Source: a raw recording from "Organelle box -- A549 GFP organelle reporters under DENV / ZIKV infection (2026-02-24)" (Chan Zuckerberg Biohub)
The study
Live human lung adenocarcinoma cells (A549), each well carrying one GFP-tagged organelle marker (MAP4, TOMM70, VPS35, ATG101, RAB11A or PEX3), were imaged in 3D on a spinning-disk confocal under dengue virus infection, Zika virus infection or no infection (two control wells).

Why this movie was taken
It is one field of well D6 (Zika virus) in a systematic collection; with this marker there are 9 Zika, 9 dengue and 17 uninfected fields. It was not chosen for what it shows. Left panel: GFP-tagged PEX3, a peroxisome marker, as a maximum projection that may not span the full cell depth, gamma 0.7, fixed contrast; the brightest parts can saturate. Right panel: the same field in label-free phase, one plane, reconstructed from brightfield. 0.352 µm per pixel. Only 4 frames, at 0, 6, 12 and 18 h after the first; filming began a few hours after virus was added, exact time and dose not given. No channel reports which cells are infected. Cells may move, divide or detach unseen between frames. No correction for bleaching, drift or focus was added. Fields of one well may overlap and are not independent replicates.

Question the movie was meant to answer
Do the number, brightness or distribution of peroxisomes, and the shape and number of the cells, change over 18 h in a Zika-exposed well, and if so how?

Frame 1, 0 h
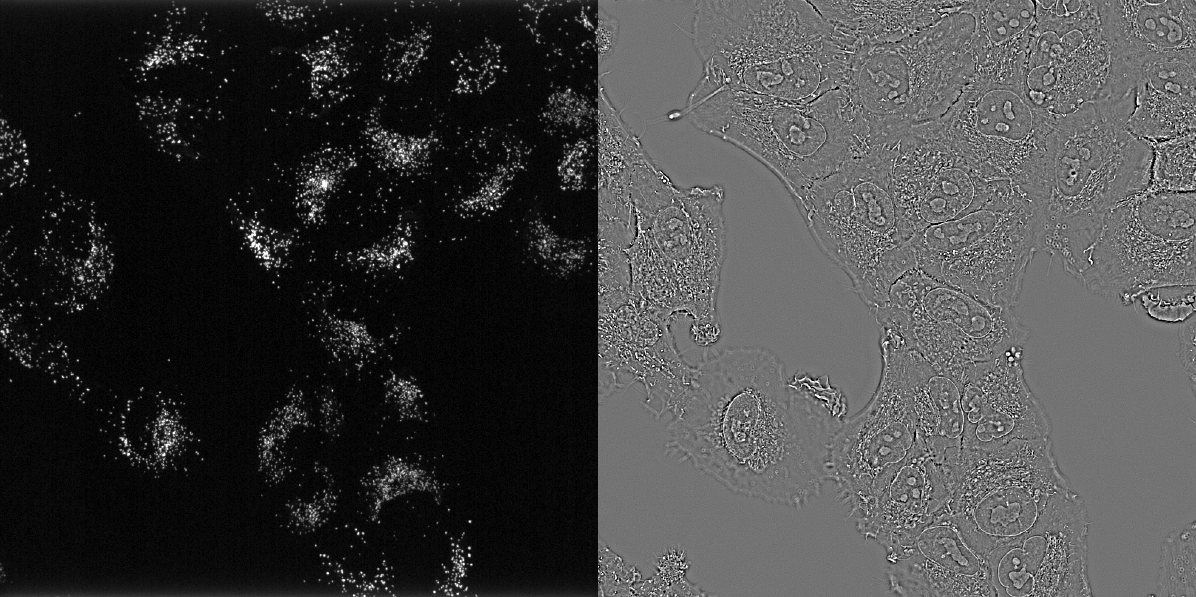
These A549 lung epithelial cells keep their peroxisomes as many separate small organelles that oxidise fatty acids, handle hydrogen peroxide and help make ether lipids. PEX3 sits in the peroxisome membrane, where it docks PEX19, the carrier for newly made membrane proteins, so each GFP punctum should mark a peroxisome or a tight group of them. Peroxisomes also carry MAVS, an antiviral signalling adaptor. In other work, Zika infection depletes peroxisomes (PMC6678468). Zika capsid alone does so in A549 cells, apparently without needing its PEX19 binding (PMC8874546). The experiment can test whether a similar loss or a rearrangement occurs here, while Zika would be replicating on remodelled ER near the nucleus.

At this point the population looks largely intact: flat cells adhere in islands with open substrate over at least a fifth of the field, and their nuclei, most oval but a few already lobed, hold prominent nucleoli. One cell between two islands spreads a broad, thin lamella that reaches toward both, and only a few sites show ruffled or blebby edges. Peroxisomes are abundant and discrete, concentrated in crescents on one side of many nuclei, with scattered ones farther out; one crescent already holds a bright focus beside its nucleus. This asymmetry probably reflects microtubule-based positioning and the thicker cytoplasm beside the nucleus. Density and brightness already vary between cells, which could come from differing reporter expression or cell depth, so neither identifies infected cells. With virus already added, this is a reference point rather than a pre-infection baseline.

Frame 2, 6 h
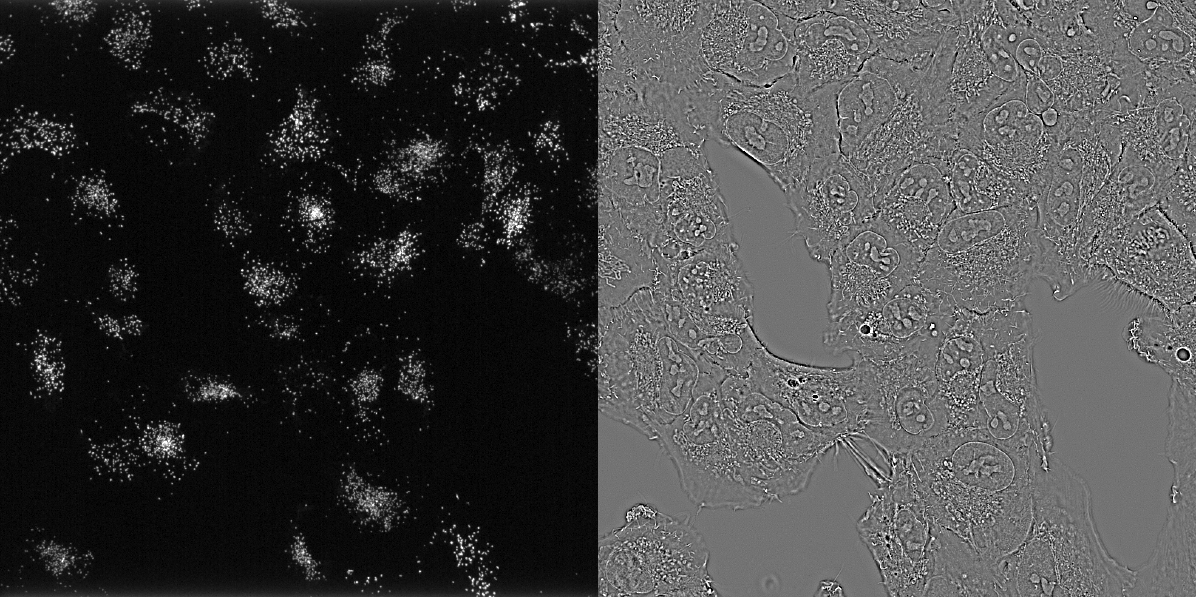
The cells are spreading, moving and dividing as a healthy epithelial sheet would. The two islands now meet across the former gap through a cell bridge with a smooth, concave edge, which suggests contractile tension. Straight fibres strung between the bridge and a neighbouring edge, probably retraction fibres, show adhesions still holding. Separate peroxisome clusters, roughly one per cell, rise from about 26 to 37, and one cell at a free edge holds coarse, rod-like bodies where its nucleus should be, with no envelope or nucleoli. That is probably condensed mitotic chromosomes, so division contributes alongside any immigration. The broad cell from the gap can no longer be identified and may have joined the bridge.

Peroxisomes remain numerous and discrete, so there is no field-wide loss. Many crescents have given way to rounder, tighter clusters: their median intensity-weighted radius falls from about 6.8 to 5.7 µm. The cell with a bright focus now has it in an indentation of the nucleus, perhaps dynein-driven gathering near the centrosome; the focus itself is not new. Crowding and cell reshaping could produce the same change. Some cells carry few or dim puncta, but low expression or cell depth could explain them. A few cells contain conspicuous round vacuoles or droplets; flavivirus-linked vacuolation is possible, but nothing here ties them to infection.

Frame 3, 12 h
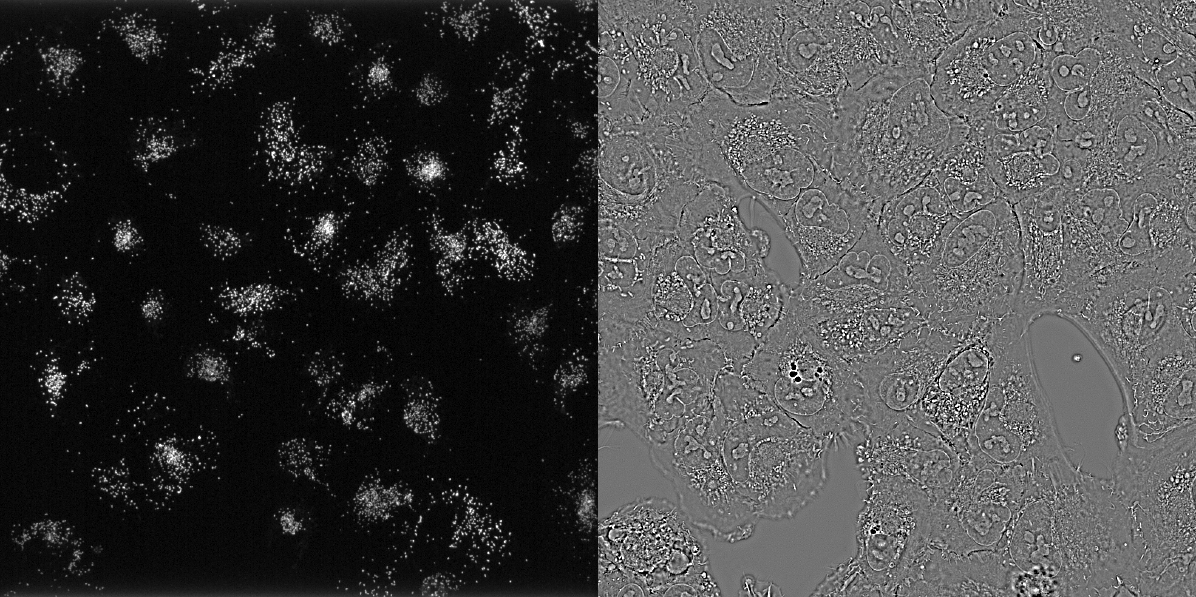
The epithelial cells have nearly completed the sheet: only a few percent of the substrate stays bare, the gap between the former islands is a narrow slit, and another open space has become an oval hole with a smooth, bowed rim. Spreading and migration, perhaps with actomyosin tension along the rim, would close it this way. Peroxisome clusters rise again, from about 37 to 42, so adhesion, motility and population growth persist despite virus exposure. The exceptions are single cells in separate places: a thick, coarsely granular cell with large round vacuoles at the remaining free edge, a contracted, dark-rimmed, granular cell inside the sheet, and a refractile, rounded body more than 100 µm from the first. Mitosis, stress or early death could explain the last.

Peroxisomes still show no field-wide loss. Several cells hold compact clusters beside the nucleus, while neighbours keep theirs dispersed, one around much of the nucleus. Many nuclei look lobed or indented around a round granular zone packed with organelles and PEX3 puncta. In other work, Zika gathers ER into large perinuclear replication compartments (PMC10754076), but similar nuclei were present here at 0 and 6 h and occur in uninfected fields, so the shape alone is weak evidence of infection. Centrosomal gathering and crowding explain it as well. A cell with dark droplets beside its nucleus, probably the bridge cell seen at 6 h, has not collapsed.

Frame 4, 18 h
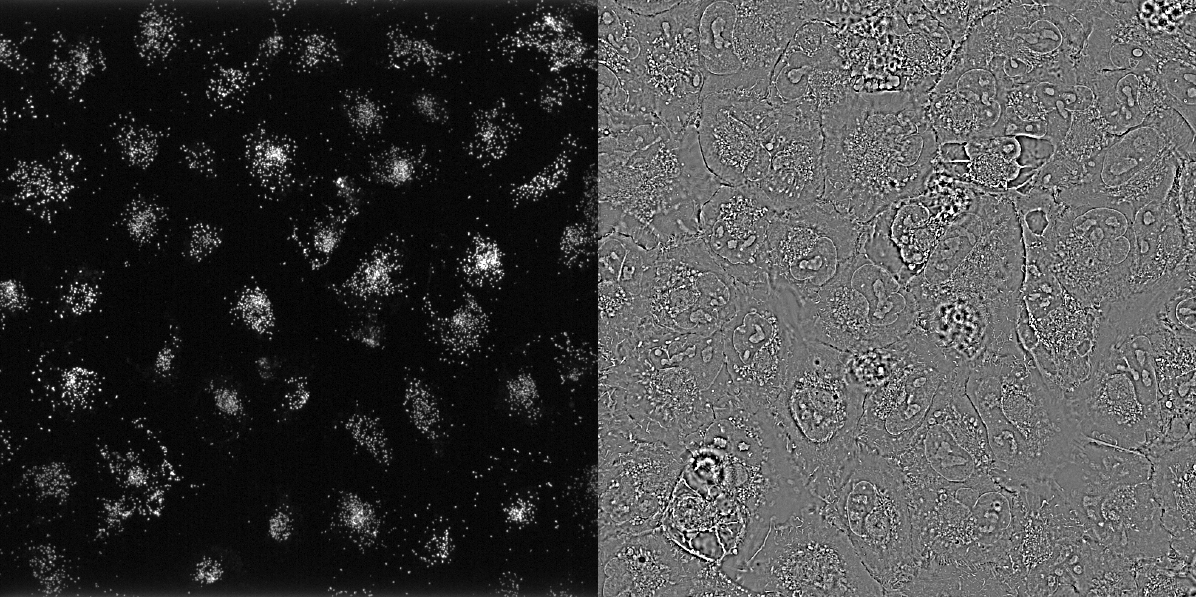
The epithelial cells have sealed the sheet: the slit, the oval hole and the last free edge are all covered, so most cells still spread and adhere, and peroxisome clusters reach about 47. Within this sheet, several cells have become condensed, coarsely granular or full of vacuoles; coarse-textured patches now cover about 6% of the field, against 1% at 12 h. An angular, shrunken cell has pulled in its edges, leaving clear spaces beside it. These cells are probably stressed or dying, perhaps being extruded as neighbours keep the layer closed. In other work, Zika fills neural progenitors with vacuoles and kills them, mostly after 24 h (PMC7697661). Wild-type A549 sheets can survive low-dose Zika for days (PMC7349056), and crowding alone can drive extrusion.

Across most cells, peroxisomes remain abundant and discrete, now often in rounded clusters with a dense centre, consistent with gathering near the centrosome. At least two compact vacuolated cells instead show only dim, hazy PEX3 signal with few puncta, while the angular cell and some other abnormal ones keep a full cluster. The dim cells could reflect local peroxisome loss, low expression, or organelles lifted beyond the projected depth. Four uninfected fields also close, and their clusters also tighten, so neither change needs Zika. At this hour their coarse-textured patches cover only about 0.1–2%, and another field of this Zika well shows about 9%. The damage therefore leans toward a Zika effect, although all Zika fields share one well and infection is not marked.

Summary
Peroxisomes in these A549 cells depend on PEX3 and PEX19 to receive membrane proteins, and they carry MAVS for antiviral signalling. Other work shows that Zika infection can reduce peroxisomes (PMC6678468), and that capsid alone does so in A549 cells without needing PEX19 binding (PMC8874546). At 0 h, well-spread cells formed islands, with discrete peroxisomes often packed in crescents on one side of the nucleus. By 6 h the islands had joined by spreading and migration, one cell was probably in mitosis, and rounder, tighter peroxisome clusters had appeared. By 12 h only small gaps and part of one free edge remained open, with compact clusters in several cells and dispersed peroxisomes in others, and a few cells were coarsely granular, contracted or rounded. By 18 h the sheet was closed, and rounded clusters with dense centres were common, probably gathered toward the centrosome. A minority of cells had become vacuolated, coarsely granular or shrunken, and at least two of these showed only hazy PEX3 signal. Most cells stayed attached with abundant peroxisomes.

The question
The movie answers the question partly. Peroxisome distribution changes: crescents at 0 h give way to rounder clusters, whose median radius (intensity-weighted) falls from about 6.8 to 5.2 µm, mostly by 6 h. Clusters also tighten in four uninfected fields, so this does not need Zika. No field-wide loss or dimming is evident: detected puncta rise from about 1,900 to 2,600 and total signal by about 40%. Separate clusters, roughly one per cell, rise from about 26 to 47, through division and possibly immigration. Puncta per cluster fall from about 75 to 60 by 6 h, then stay near 56–60, within or close to the range of uninfected fields at 18 h (55–67); overlap, saturation and limited projection depth could hide moderate changes. Abnormal cell shapes are clearest at 18 h, when coarse-textured patches cover about 6% of this field and 9% of another from the same Zika well, against 0.1–2% in the four uninfected fields. Damage is therefore the change most likely linked to Zika, but with one Zika well and no infection marker the cause is not proven.

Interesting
1. Peroxisome crescents became rounder clusters as free edges disappeared, and clusters also tightened in uninfected fields. Cells may lose front-rear polarity and gather peroxisomes along microtubules. I am fairly sure of the shift, and think crowding is its likelier cause. Label centrosomes and microtubules, inhibit dynein, and compare at equal density.

2. Many nuclei are lobed or indented around a round, organelle-rich zone. Zika concentrates ER beside the nucleus in other work (PMC10754076), but similar nuclei occur here at 0 h and in uninfected fields, so shape alone cannot mark infection. Stain NS3 or double-stranded RNA with a lamin marker, and ask whether infected cells have deeper indentations.

3. Vacuolated cells at 18 h sit within a closed sheet, more of them than in the uninfected fields checked. At least two hold few PEX3 puncta, while other abnormal cells keep theirs. They may be dying and being extruded, with peroxisomes destroyed or lifted out of view. The excess is clear in two fields, the fate uncertain. Image every few minutes through full depth with a death dye, then stain PMP70, catalase and viral antigen, using several wells per condition.

